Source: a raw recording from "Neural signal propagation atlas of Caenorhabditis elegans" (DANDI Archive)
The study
The authors activate single head neurons of immobilized, awake C. elegans one at a time with light, image calcium across the head, and compare how activity propagates with the anatomical wiring.

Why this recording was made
It is one of many (113 wild-type-background animals, up to 40 min each, a mostly random sequence of neurons, about one pulse every 30 s), not chosen for what it shows. Young adult, strain AML462, neurons expressing nuclear GCaMP6s (brighter = more calcium) and the light-activated actuator GUR-3/PRDX-2. Left: fluorescence. Right: dF/F against the first 7 s, orange up, blue down, saturating at +/-100%, each frame averaged with the one before. Each frame is a maximum projection of about 25 spinning-disk planes, so depth is lost; 2 volumes/s, 0 to 58.99 s. A ring marks the laser's aim from 3 s before a pulse, red during it: neuron FLPR at 7.7-8.2 s (34% from left, 69% from top of each panel), an unidentified neuron at 39.9-40.4 s (16%, 75%). A flash only during a pulse can be laser artefact. Motion and bleaching are uncorrected; movement gives paired orange and blue edges. Scale not recorded; the view may be rotated or mirrored.

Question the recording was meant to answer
Does calcium change in the targeted neuron or in others after each pulse, where, when and in which direction?

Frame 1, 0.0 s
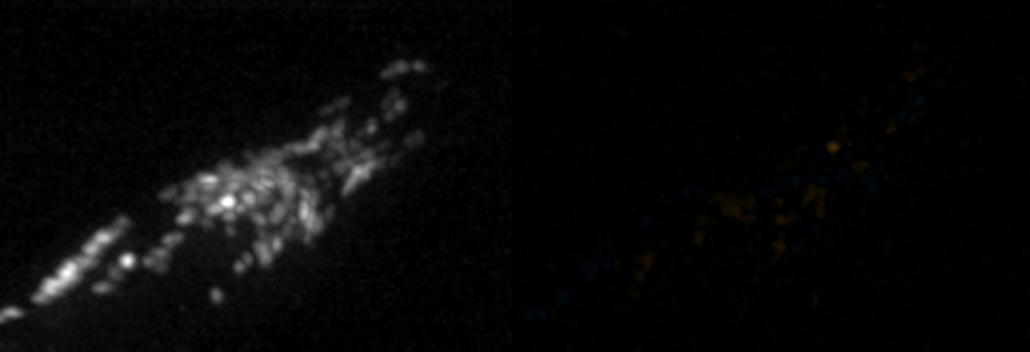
These are the neurons of an immobilized, awake worm's head, each seen as a nucleus filled with GCaMP6s. The crowded middle is probably the ganglia around the nerve ring, the neuropil where most head neurons exchange chemical synapses and gap junctions; neuropeptides can also carry signals without wiring. The sparse nuclei at one end probably lie toward the nose, while the tight bright row at the other is probably the retrovesicular ganglion leading into the ventral cord.

The first target, FLPR, sits among the scattered nuclei behind the main cluster. In other work, FLP neurons sense harsh head touch and noxious heat, and synapse onto command interneurons such as AVA and AVD that drive reversals. Light acting through GUR-3/PRDX-2 should depolarize FLPR and raise its calcium, testing which partners follow. Nuclear calcium lags and smooths electrical activity.

The network is now at unstimulated baseline, with no ring or pulse yet. The dF/F signal is only faint and mixed: a weak rise over the middle ganglia, one small spot toward the nose, and slight decreases along the row, consistent with modest spontaneous activity, noise or tiny shifts. A few nuclei are much brighter, but that may reflect indicator expression or overlapping cells as much as calcium.

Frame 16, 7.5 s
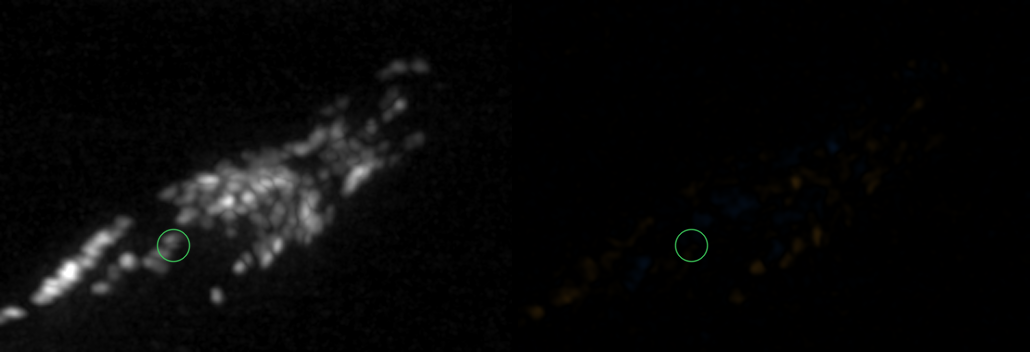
The network is still unstimulated just before its first pulse: FLPR has been aimed at but not yet lit, so nothing so far can be a response to it. Its nucleus and the neighbours sharing the aiming ring show no clear dF/F change, which gives a quiet starting level for the target.

The clearest change is in a small neuron toward the nose, which has lost about half of its fluorescence in a smooth, slowing decline since the first frame. Its calcium was probably being cleared after earlier activity, although adaptation to the imaging light or a loss of focus could look the same. A patch beside the brightest nucleus of the middle cluster has also begun to fall from about 5 s.

Other changes are small and mixed. The row of probable ventral-ganglion neurons and some nuclei along one flank have edged up, while the brightest middle nucleus and the bright one near the row look slightly dimmer, within the jitter between volumes. Bleaching alone would not raise some cells while lowering others; modest spontaneous drift or a slight shift of the head could. Weak changes of this size after the pulse should not be credited to FLPR.

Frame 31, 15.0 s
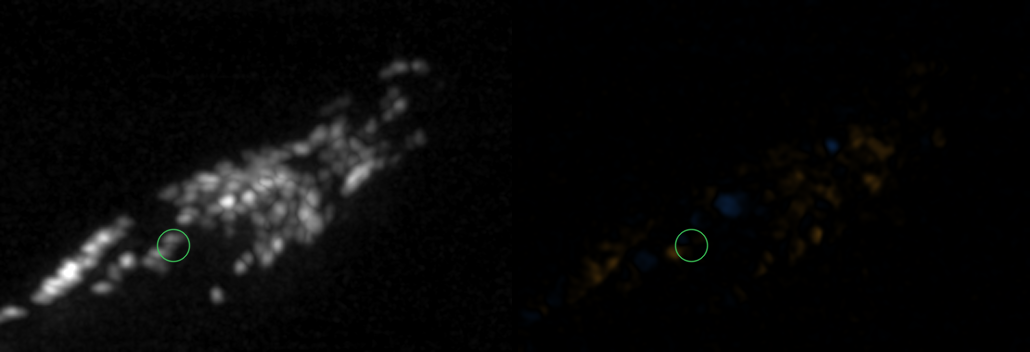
FLPR has now been lit, but its nucleus shows no clear, lasting calcium rise through 15 s. Its spot roughly doubles in brightness in the single volume taken during the pulse, with a haze around it, and is back to or slightly below baseline half a second later, so that flash is mostly laser artefact. Successful activation is not established; the pulse may have been too weak, the response hidden by projection, or still to come, since in other recordings of this dataset targeted nuclei often begin to rise only 1.5-5 s after the light. A small rise appears at the edge of the aiming ring about 4-5 s after the pulse, in a neighbour or from a slight shift.

Elsewhere the network drifts slowly. Neurons in the nose-side half of the ganglia gain calcium gradually, by about 20-40%, and the probable ventral row follows unevenly. One flank nucleus, already raised before the pulse, peaks near 11-12.5 s and then eases. A patch beside the brightest middle nucleus falls and stays low, while the small nose-side spot remains low; both decreases began beforehand. Delayed synaptic or peptide signalling is possible, but spontaneous activity or movement fits equally well. Two saturated discs at 10 s lie off the animal, lack fluorescence counterparts and are not neurons.

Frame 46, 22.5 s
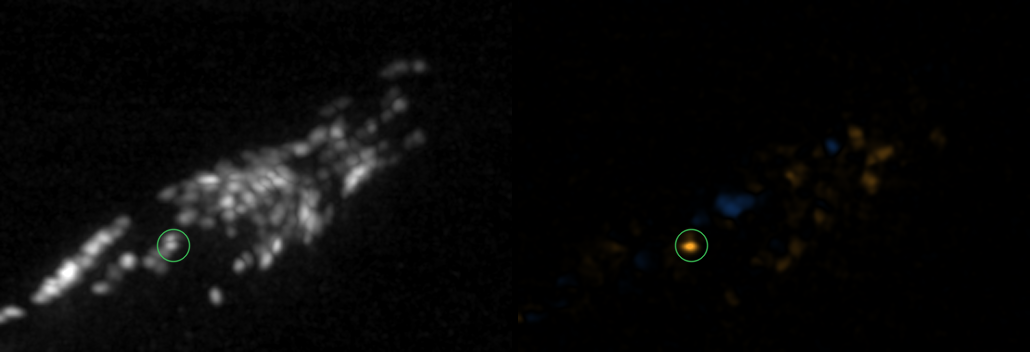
A nucleus at the aim point, probably FLPR, is now steadily gaining calcium, and this is the first strong, localized change after the pulse. Its rise starts near 15 s, is about a third above baseline at 16-17.5 s, has doubled by 19-20 s and has about tripled by 22.5 s. It has no paired decrease beside it, so a calcium rise is more likely than movement.

The onset comes about 7 s after the light ended, too late for a laser flash. Targeted nuclei in other recordings of this dataset often show a similar slow ramp after a gap of 1.5-5 s, so slow signalling from GUR-3/PRDX-2 with nuclear lag is the likeliest cause; the gap here is longer than those, and delayed network input, spontaneous activity or an overlapping neighbour remain possible. The nucleus beside it in the ring also rises, later and less.

No other neuron shows a comparable rise. Nose-side ganglion neurons stay modestly raised and the probable ventral row drifts back toward baseline. The two earlier decreases persist, and the one in the middle cluster now spreads onto the brightest nucleus itself, which dims from about 16-20 s. None of these clearly follows the ramp, so propagation from FLPR is not shown.

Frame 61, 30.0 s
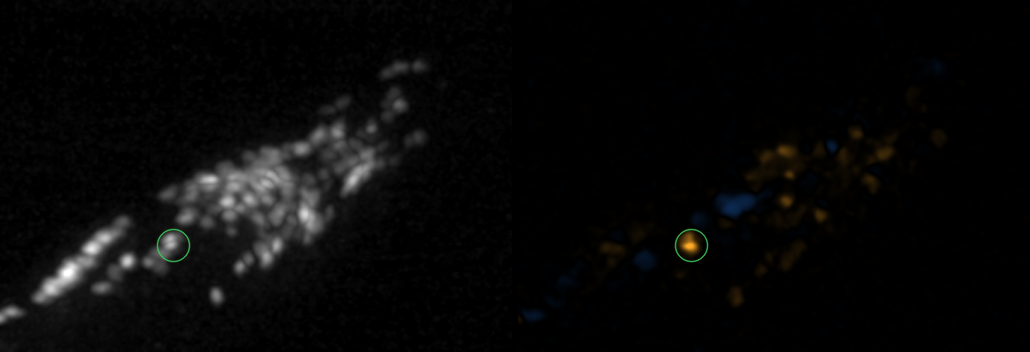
The probable FLPR nucleus has moved from a ramp to a sustained high-calcium state. Apart from swings between volumes that are probably movement, such as a dip near 24 s, it holds at nearly three times its starting level from about 23 s to 30 s, more than 20 s after the light. Ongoing depolarization or slow calcium clearance could hold it up. The nucleus beside it inside the ring roughly doubles, about 2 s behind; it is probably a neighbour that was also lit or is coupled to FLPR, although overlap could produce it.

A second set of neurons now joins. Middle-ganglia neurons along one edge gain modest calcium from about 23-25 s, most clearly at the end away from the nose, and a small neuron deeper in the cluster rises over the same seconds to about 80% above baseline near 29 s and stays well raised. They follow the FLPR ramp and could be downstream, but no pulse marks their onset, so spontaneous activity is equally plausible.

The probable ventral row rises unevenly at 24 s, as FLPR dips, suggesting a slight shift; its far end then falls below baseline. The brightest middle nucleus keeps losing signal along with the patch beside it, and is down by about a third.

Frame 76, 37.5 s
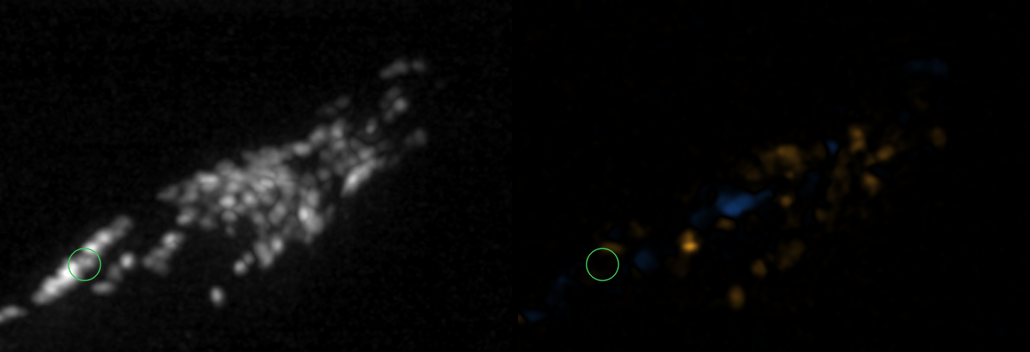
The probable FLPR neuron holds its calcium near plateau until about 36 s, almost 30 s after the light, then looks somewhat weaker at 37.5 s. Calcium entry and clearance may have been nearly balanced, with clearance now starting to win, but one lower reading does not establish recovery. The weaker signal beside it in the same spot also persists.

Along the flank on FLPR's side, the isolated nucleus and one nearer the main cluster fade by 32.5 s, jump together at 33.5-34 s, and drop back within a volume. They flicker together from volume to volume while nuclei near the nose tip and beside the row flicker the opposite way, so a slight rocking in depth explains these steps better than shared input. The same tilt may contribute to the slow dimming of a pair of nuclei at the nose tip. The deep middle neuron and the edge group stay raised, and the decrease on and beside the initially brightest nucleus deepens slightly, so no new spread from FLPR is evident.

The next aim point lies in the probable ventral row, still unlit and near baseline. FLPR has not returned to rest, so the second test begins on an already changed background.

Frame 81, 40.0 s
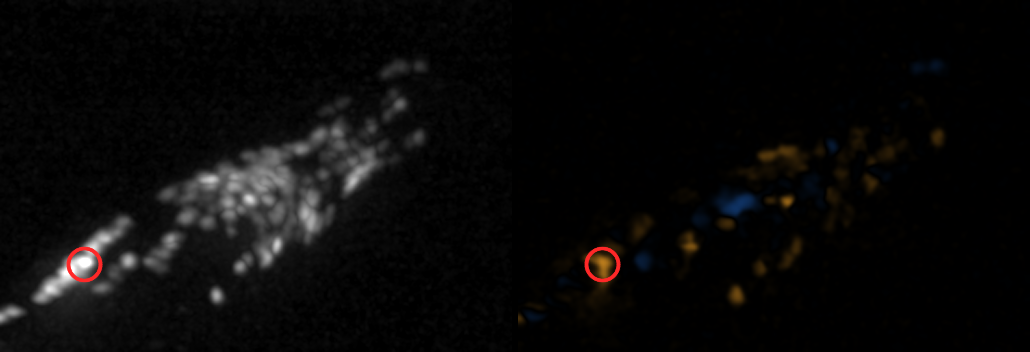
The second target, an unidentified neuron in the probable ventral row, is now under the light, and its spot brightens abruptly. It was near baseline through 39.5 s, then becomes clearly raised within one volume, with a faint haze spreading beyond the nucleus. Nuclear GCaMP6s usually reports a rise more gradually, and cells do not explain the haze, so scattered laser light probably contributes. Only a signal that outlasts the pulse would establish activation.

A row neuron toward the main cluster also looks higher at this moment, but it was already faintly and unevenly raised from 38.5 s. Stray light or a slight shift, which the altered outlines of the middle nuclei suggest, could explain the step.

The network was already on the move before this light. From about 38.5 s the small deep neuron climbs from its raised level to about double its baseline, the nucleus beside it rises from baseline, and one end of the edge group strengthens, while the nose-side neurons start to lose the calcium they had held. The second stimulus did not start these changes.

The probable FLPR nucleus is weaker than at its plateau but remains above baseline, consistent with slow calcium clearance.

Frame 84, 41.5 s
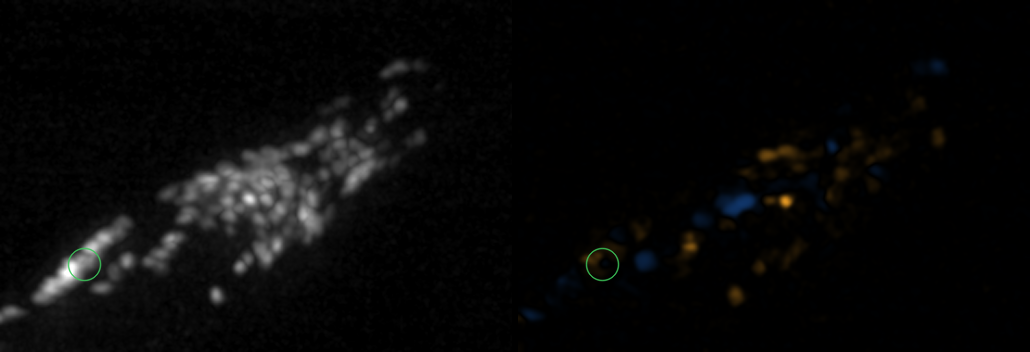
The second target shows no sign of lasting activation yet: the abrupt brightening in its spot disappears with the light. Its nucleus already looks dim in raw fluorescence at 40.5 s; the signal still seen in dF/F then includes averaging with the lit frame. By 41 s the centre is at or slightly below baseline, so the flash was mostly laser artefact. That does not settle the test, because targeted nuclei in other recordings of this dataset also dip after the flash and rise only 1.5-5 s later. The nucleus along one edge of the aim spot, however, stays about 45% above its starting level after the light, up from 10-20% just before. It may have been excited by the same pulse, although a slight shift toward it could look alike.

The row neuron toward the main cluster wavers, and the nucleus beside the row stays low; neither changes beyond its usual jitter.

The deep middle neurons keep gaining calcium through 41.5 s, as does the end of the edge group away from the nose, while the nose-side neurons continue to ease. All of this continues the pre-pulse trend, probably from spontaneous or network activity. The probable FLPR neuron stays moderately raised, still short of rest.

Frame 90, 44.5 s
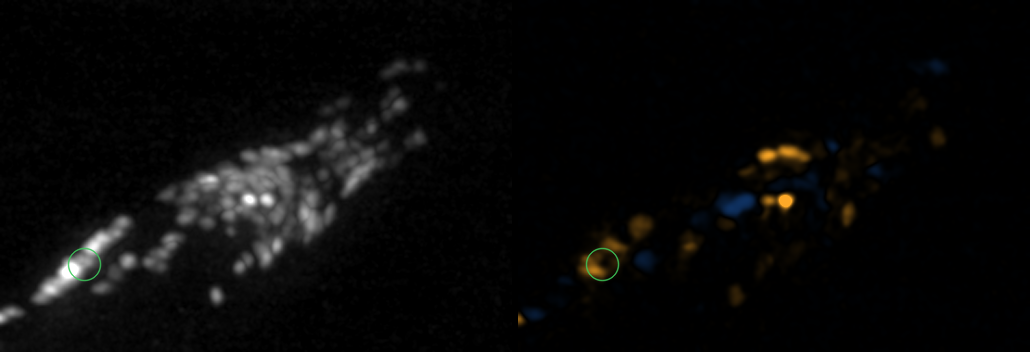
The network now shows its broadest coordinated calcium change so far, and the second target takes part. Its nucleus, at baseline at 41.5 s, has crept to about 30% above it, and the nucleus along the edge of the aim spot to about 55%. A slow rise beginning some 1.5 s after the light fits direct activation, as in targeted cells of other recordings, but the whole row is rising too: its next neuron toward the main cluster climbs from a flat level at about 42 s to 50-60% by 44.5 s, and the one at the end follows.

The deep neuron saturates in dF/F by about 43 s, and the nucleus beside it nearly doubles and is now the brightest in the cluster; it is a separate cell that began rising before the pulse. The edge group strengthens sharply from about 42 s, though its end away from the nose was already climbing before the light. Across the ganglia, a neuron on the nose-facing flank leaves a flat baseline near 42 s and has about doubled. Together with the row neurons it is the best-timed candidate for a response.

The nose-side neurons meanwhile lose most of their earlier rise. Such opposite changes suggest a switch between network states, already under way when the pulse came, which the pulse may have pushed along or merely overlapped. The probable FLPR signal weakens further, consistent with continued clearance.

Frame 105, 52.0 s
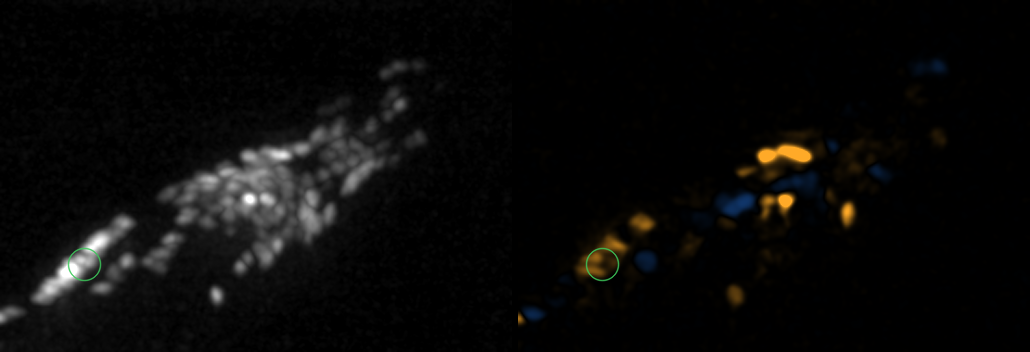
Most of the newly recruited neurons now hold a strong, lasting calcium state. The edge group saturates in dF/F by about 47-48 s; its end away from the nose levels off at about four times baseline, while its other end is still climbing at 52 s. Such persistence suggests continuing calcium entry, probably from sustained depolarization. The deep neuron and its neighbour are just past their peaks but remain high.

The neuron on the nose-facing flank triples by about 49.5 s, then eases slightly. In the probable ventral row, the neuron nearest the main cluster has about doubled, the next is 70-90% up, and the second target holds about 35% above baseline, with the nucleus beside it at 75-100%. The pulse may therefore have activated its target slowly and recruited row neighbours. The target's own rise is smaller than theirs, though, so shared input to the whole row, or spread of the light, explains it as well. The onset of the deep neurons before the light keeps spontaneous activity in play.

Nose-side neurons are back near baseline, and cells between the edge group and the deep pair fall steadily to about a third below theirs; inhibition, loss of excitation or a shift in depth could explain this. The probable FLPR signal has fallen to about 30% above baseline by 50-52 s, showing slow recovery.

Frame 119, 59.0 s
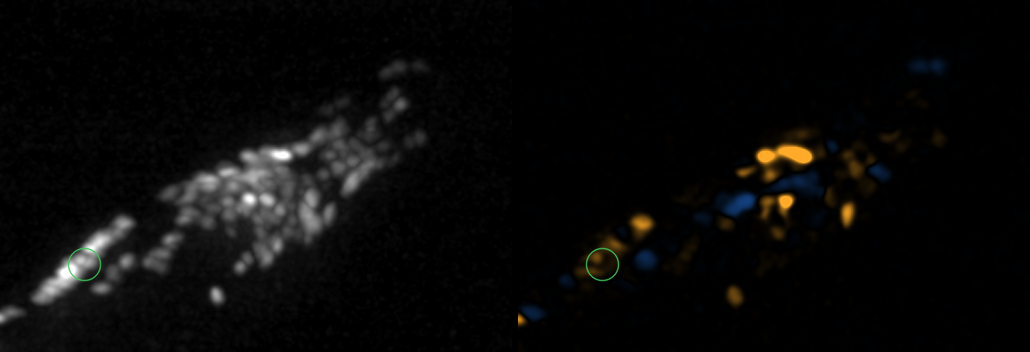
The network ends in a sustained, patchy high-calcium state with no new broad spread. In the edge group, the neurons toward the nose rise further, to more than four times baseline by about 54-56 s, then level off, and small neurons just inside it gain calcium to nearly double. The deep pair remains high while easing slowly. Recurrent excitation, sustained input or long depolarized states could maintain these signals. The initially brightest middle nucleus is now down by more than half, and the cells between the edge group and the deep pair keep dimming before levelling off; inhibition, adaptation or displacement could lower them.

The second target never develops a rise as large as FLPR's: it stays about a third above baseline and eases slightly by 58-59 s. The nucleus beside it stays high, the next row neuron loses some of its gain, and the row neuron nearest the main cluster holds at more than double its baseline, without showing that the target drove it. A nose-side neuron becomes clearer from about 53 s and strongest around 58 s, too late to assign to the pulse.

The probable FLPR signal wavers about 20% above baseline. One trial per target cannot separate evoked propagation from spontaneous activity; repeated pulses would be needed.

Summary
In this immobilized worm's head, neurons exchange signals through synapses, gap junctions and neuropeptides, and nuclear GCaMP6s reports their activity slowly. FLPR was lit at 7.7-8.2 s; its spot flashed in one volume and then stayed quiet. A nucleus at its aim point, probably FLPR, gained calcium from about 15 s, reached nearly three times baseline by 23 s, held to about 36 s and was still 20-30% up after 50 s. The second target, in the probable ventral row, flashed during its 39.9-40.4 s pulse, fell back by 41 s, then rose from about 42 s to a third above baseline and stayed there.

Larger activity appeared elsewhere. A deep middle neuron and an edge group rose modestly from 23-25 s and climbed again from about 38.5 s, before the second light. From about 42 s the edge group, row neurons and a neuron on the nose-facing flank rose strongly and stayed high, while nose-side neurons lost their earlier rise. The network was therefore changing state between and across the pulses, probably in part spontaneously.

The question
The movie answers partly. Calcium rose in a nucleus at FLPR's aim point about 7 s after the light. In four other recordings of this dataset, five of seven targeted nuclei flashed, dipped and then ramped after 1.5-5 s, so slow direct activation is likely, though FLPR's delay is longer. The second target's rise (44.5-59.0 s) has the same form but is small, and its row neighbours rose more, so direct activation is plausible but unproven.

Other neurons changed after the pulses. No clear jump followed FLPR's light within 6 s. After the second, about eight of some 57 nuclei measured rose by more than half within several seconds. The row neurons and the flank neuron, flat until about 42 s, are the best-timed candidate responses; the deep pair and one end of the edge group began beforehand. Decreases were mixed: a small nose-side neuron and a patch beside the brightest middle nucleus fell before any pulse, that nucleus itself from about 16-20 s, and the nose-side neurons from about 38 s. Propagation from either target is not established by one trial each.

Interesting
1. Nose-side neurons fall as the deep, edge and row neurons rise, from about 38 s to 46 s. Mutually exclusive network states are known in this animal, where forward runs and reversals alternate (PMC8570696), so this may be a fictive motor switch that the second pulse joined rather than started. The opposite changes are fairly certain, their meaning not; identifying the cells by NeuroPAL and recording without pulses would test it.

2. The probable FLPR nucleus ramps late, then recovers over tens of seconds. Slow GUR-3/PRDX-2 signalling or recurrent input could explain it. The time course is fairly certain, its cause not. Repeated pulses, actuator-free controls and mutants blocking synaptic or peptide release would help.

3. A decrease starting beside the brightest middle nucleus spreads onto that nucleus, which loses more than half its signal by the end, while the bright nucleus beside the ventral row dims by about 40%. Both cells may be leaving an active state or adapting to imaging light. Confidence is moderate, because slight rocking in depth also moves signals here; longer dim-light baselines and tracking in depth would test this.

